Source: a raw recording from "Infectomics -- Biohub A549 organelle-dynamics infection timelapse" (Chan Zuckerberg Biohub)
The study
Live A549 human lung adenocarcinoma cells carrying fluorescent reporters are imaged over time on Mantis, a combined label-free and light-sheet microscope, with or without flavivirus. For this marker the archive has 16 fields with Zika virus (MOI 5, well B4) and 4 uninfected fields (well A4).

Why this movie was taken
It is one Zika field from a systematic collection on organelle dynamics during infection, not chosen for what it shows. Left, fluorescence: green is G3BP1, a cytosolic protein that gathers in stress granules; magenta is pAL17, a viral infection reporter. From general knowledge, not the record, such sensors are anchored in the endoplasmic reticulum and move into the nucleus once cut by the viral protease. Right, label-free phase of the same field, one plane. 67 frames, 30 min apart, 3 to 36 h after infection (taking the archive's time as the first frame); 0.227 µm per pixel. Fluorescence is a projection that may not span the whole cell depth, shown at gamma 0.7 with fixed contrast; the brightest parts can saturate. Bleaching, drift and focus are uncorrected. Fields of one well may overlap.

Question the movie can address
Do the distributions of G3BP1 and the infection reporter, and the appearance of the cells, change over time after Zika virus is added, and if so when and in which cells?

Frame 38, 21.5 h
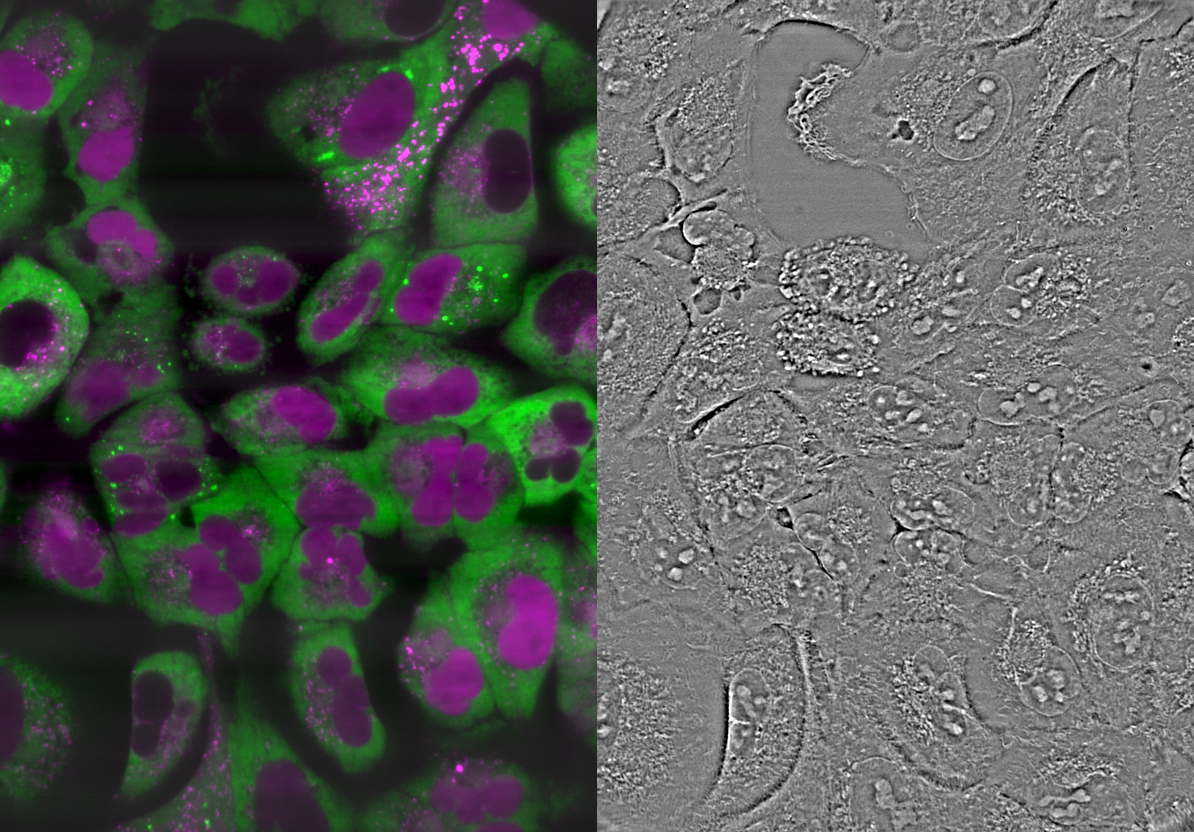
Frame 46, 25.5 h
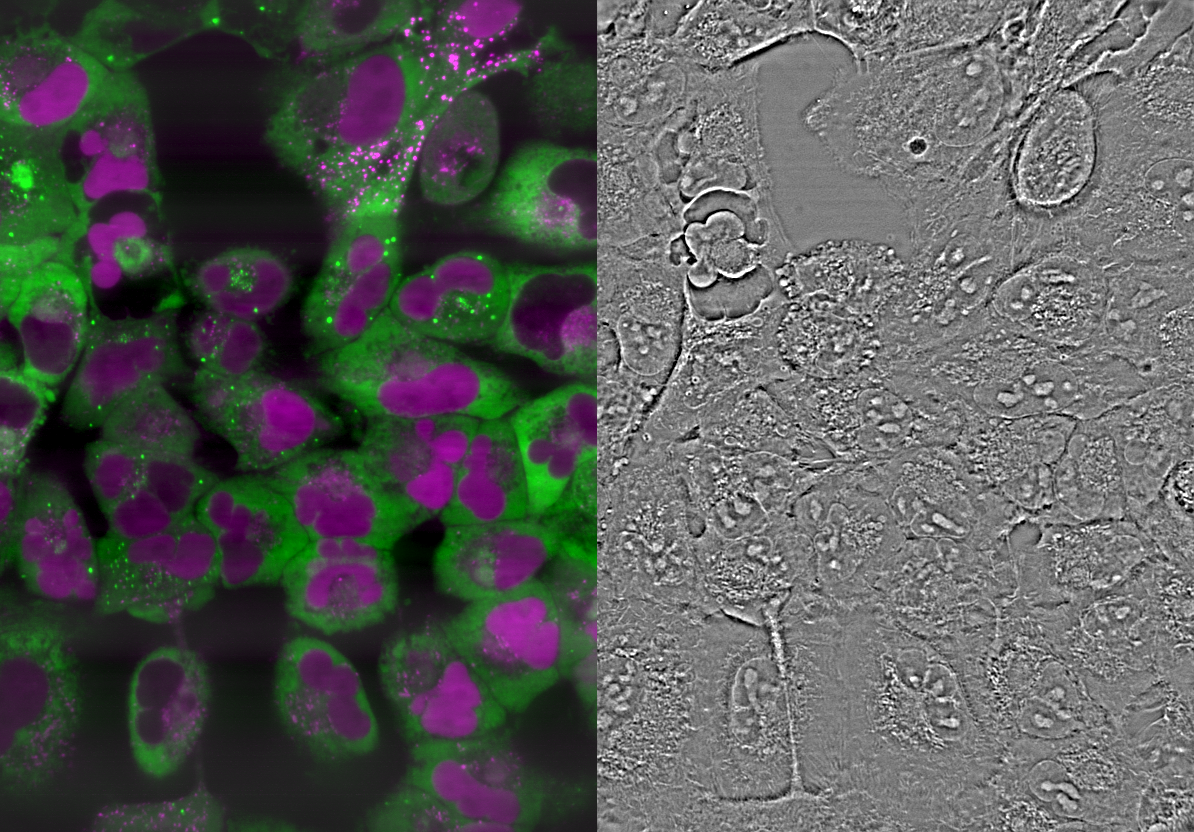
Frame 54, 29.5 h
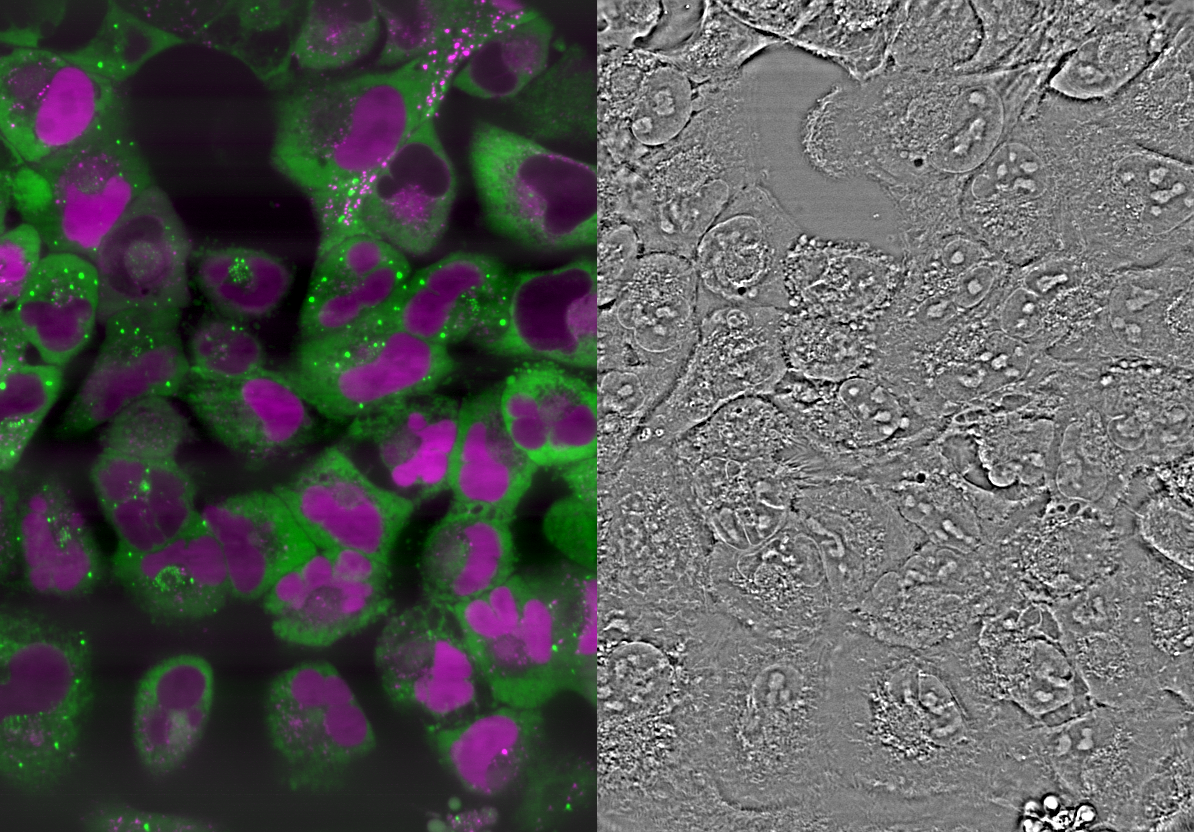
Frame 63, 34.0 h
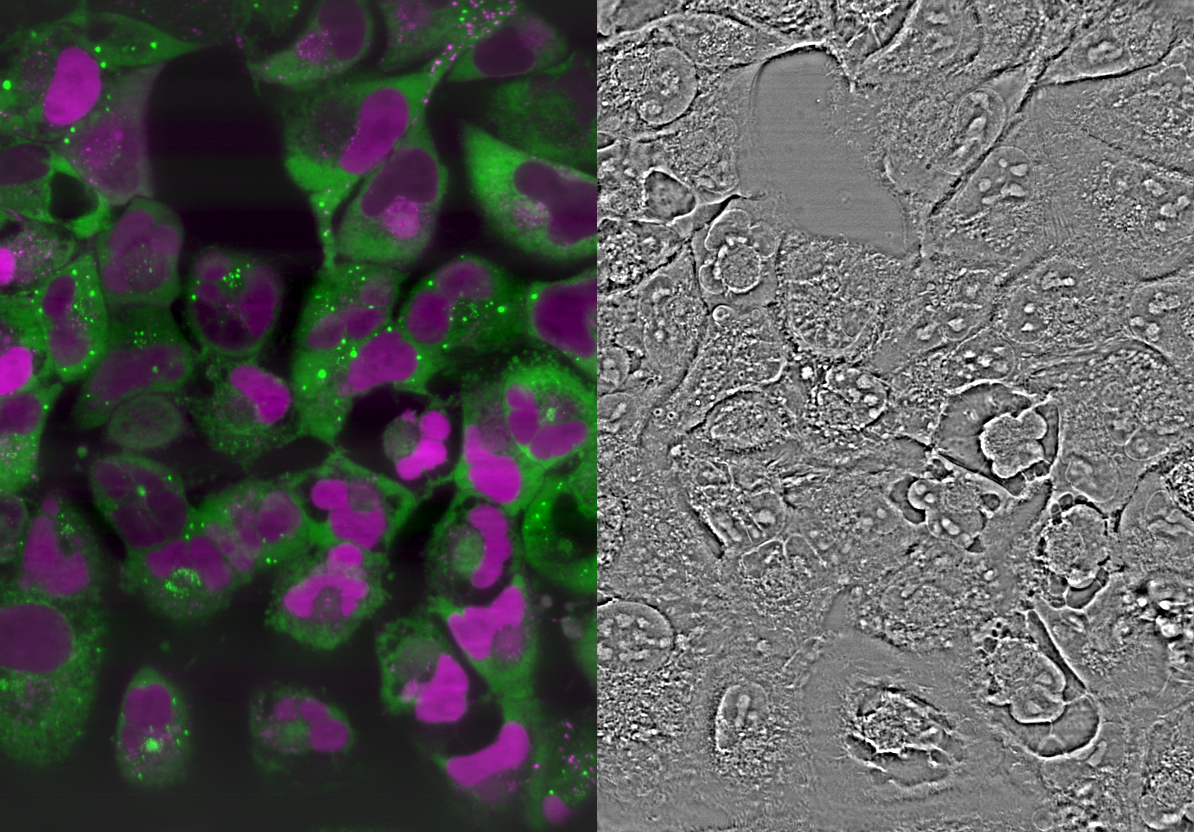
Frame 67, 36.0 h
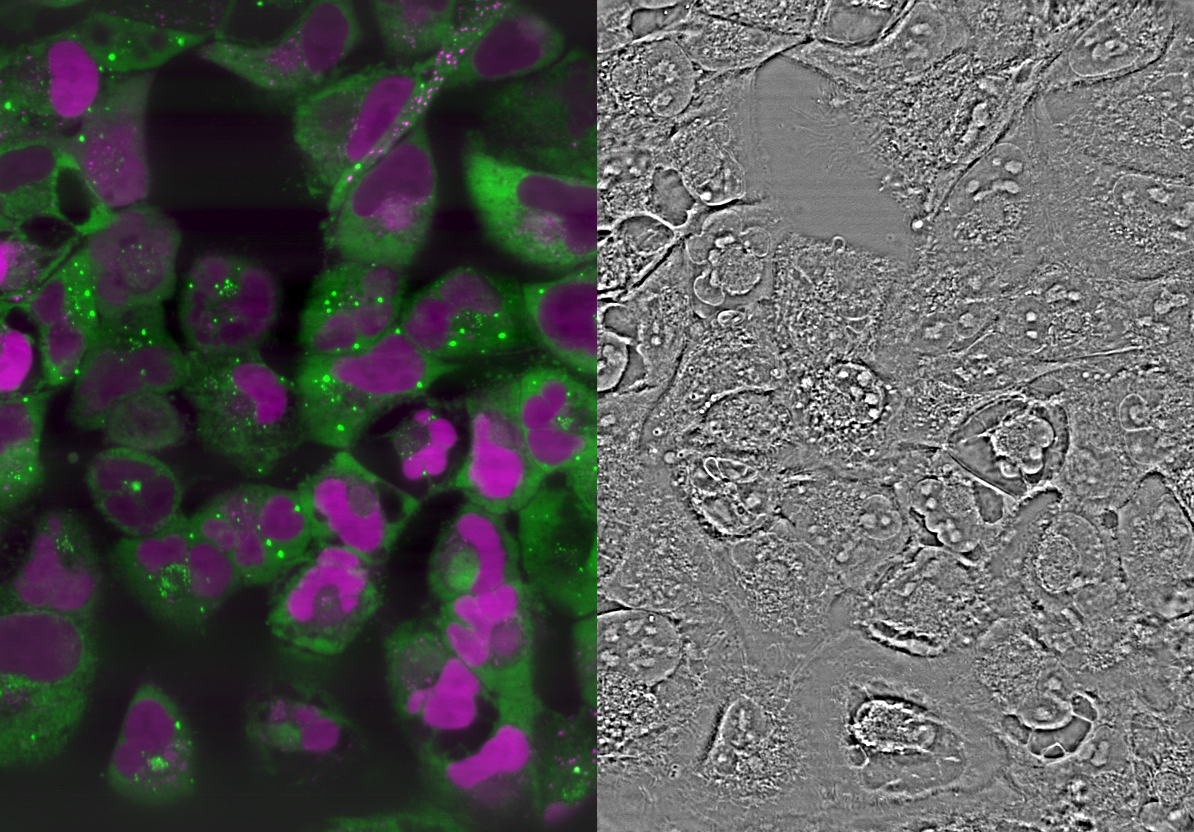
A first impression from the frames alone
Abrupt nuclear pAL17 leak that is not followed by re-import for hours. The lower sister loses most nuclear pAL17 to its cytoplasm between 29.0 and 29.5 h. The upper sister does so between 33.5 and 34.0 h. Neither rounds or divides. After mitosis in this field, re-formed nuclei regain pAL17 within 30 to 60 minutes, yet the lower sister's nucleus stays pale to 36 h and the upper's for the 2 h still visible. A brief rupture that is repaired should allow re-import, so the lasting loss suggests failed nuclear import, an unrepaired envelope, or removal of the import signal. This could be a late step in virus-linked injury, delayed from the vacuole phase and different in timing between sisters.

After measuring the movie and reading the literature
Three nuclei leak; two refill within 90 minutes
Late in Zika infection, three misshapen nuclei suddenly lost much of a nuclear reporter without the cells dividing, and two of them regained most of it within 30 to 90 minutes, as expected if the nuclear envelope briefly opens and reseals.

What cannot be tested comes first. There is no envelope or chromatin marker, frames are 30 min apart, fluorescence is a projection, and uninfected cells hold little nuclear pAL17 to leak. Envelope rupture is therefore inferred, and its dependence on virus is not tested.

What is seen: two sister cells, born about 20 h after infection, each lose nuclear pAL17 within one interval. The lower goes from tenfold nuclear excess at 29.0 h to equality at 29.5 h; the upper from sixteenfold to 1.3-fold between 33.5 and 34.0 h. The cytoplasm brightens, the nuclear outline and nucleoli persist, and the cells do not round. A neighbouring nucleus is nearly steady. So the first reader's drops are real.

The claim of no re-import is wrong for the lower sister. Its nucleus stays pale at 30.0 h but by 31.0 h has 84% of its earlier integrated signal and 93% of its 28.5 h brightness. The supplied stills skip 30.5 h. A third nucleus, in field_B_4_000002, falls and refills within 30 min without rounding. Near-full refill is thus seen in 2 of 3 nuclei; the upper sister recovers only partly in the 2 h left.

The lower sister later dims again, with dips at 32.0, 33.0 and 35.5 h on a declining trend. This could be further partial leaks, seen in 1 of 3 nuclei, but it never returns to equality by the bottom patch and could be partly focus, stripes or weakening import.

Evidence against a clean rupture-and-reseal account: whole-cell signal fell 18%, 31% and 23% at the three drops. A one-sided or incomplete projection could produce this, and could exaggerate a drop, but it would not by itself raise cytoplasmic pAL17 at the same frame. Nuclear G3BP1 rose in both sisters yet did not fall back in the lower one, and was uninformative in the third cell.

All three nuclei were deformed, but many deformed nuclei did not leak and no rate was measured. Vacuole loss just before the lower leak and a bright ball shed before the upper one are single coincidences.

The record has no paper. Nearest opened work, PMC4962089, reports repeated ruptures in lamin-deficient cells, recovering with a half-time near an hour. PMC7354628 shows Zika nucleoporin and envelope damage in fixed cells. What is left as new is the setting alone: three leaking nuclei in two of four Zika fields opened, none recognised in two uninfected fields. Minute-scale imaging with a rupture marker and a constitutive nuclear reporter in both conditions would decide.

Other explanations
1. Lasting import failure or loss of the import signal (first reader's options): about 5% as the sole cause. Against: refill in 2 of 3. For, as an addition: the lower sister's declining plateau and the upper's incomplete recovery; about 30% that weak import contributes.
2. Pore damage by the viral protease without rupture: about 10%. For: Nup loss published for Zika (PMC7354628); G3BP1 stays raised in the lower nucleus. Against: speed and reversal.
3. Mitosis or aborted mitosis: about 3%. Against: outline and nucleoli in phase across the step; true mitoses look different.
4. Focus, projection, overlap or shadow stripes: about 4% for the first drops; about 35% for the lower sister's later dips. Against for the drops: steady neighbour, cytoplasm gains signal. For: sums not conserved.
5. Dying-cell permeabilisation: about 5%, highest for the upper sister, which does not refill. Against: signal mostly stays in the cell, cells attached at 36 h.
Probabilities overlap where causes can add.

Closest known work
Nearest, PMC4962089 (opened, passages): repeated nuclear ruptures in lamin A/C-deficient cells seen as sudden NLS-reporter loss; recovery half-time 54 ± 44 min, fast and slow groups, slower in nuclei rupturing repeatedly; wild-type human HT-1080 cells rupture at low frequency. Same: step loss, refill time. Differs: no virus, lamin knockout, nuclear reference marker. Left as new: only the setting, three nuclei in a Zika-treated well.
PMC7354628 (opened, passages): DENV and ZIKV alter nucleoporins and envelope in Huh-7; cites kidney-shaped nuclei and NS3-lamin association. Differs: fixed cells, no live leak or refill.
PMC13392929 (opened, passages): review, NS3 cleavage of Nups; no rupture in the passages returned.
PMC7381349 (opened, passages): ZIKV and PML bodies, mitochondria; no rupture in the passages returned.
Not opened, abstract openings only: PMC9640912 (live protease reporter and ER in DENV); PMC13517270 (Zika juxtanuclear replication compartment); PMC8928808 (curvature favours rupture); PMC8725468 (deformed nuclei rupture and reform).

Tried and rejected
Whole-frame background gave near-zero or negative cytoplasm because of light-sheet stripes; replaced with row-wise background. The bottom patch falls on a nuclear lobe at frame 53; the right patch probably on a lobe at frame 63.
Automated scan for abrupt falls of local pAL17 peaks finds both target events, but most other hits are puncta, migration, mitosis or debris. Only hits from about 14 h were inspected by eye, so it is neither exhaustive nor a rate.
Automatic masks dilute the third cell's N/C.
Overlap test peaked on the panel seam: uninformative. The third cell's surroundings look different.
field_B_4_003000 frames 64-65: a bright nucleus moves or disappears; unresolved, not counted.
No further measurement was possible at the revision stage, as one tool call remained.

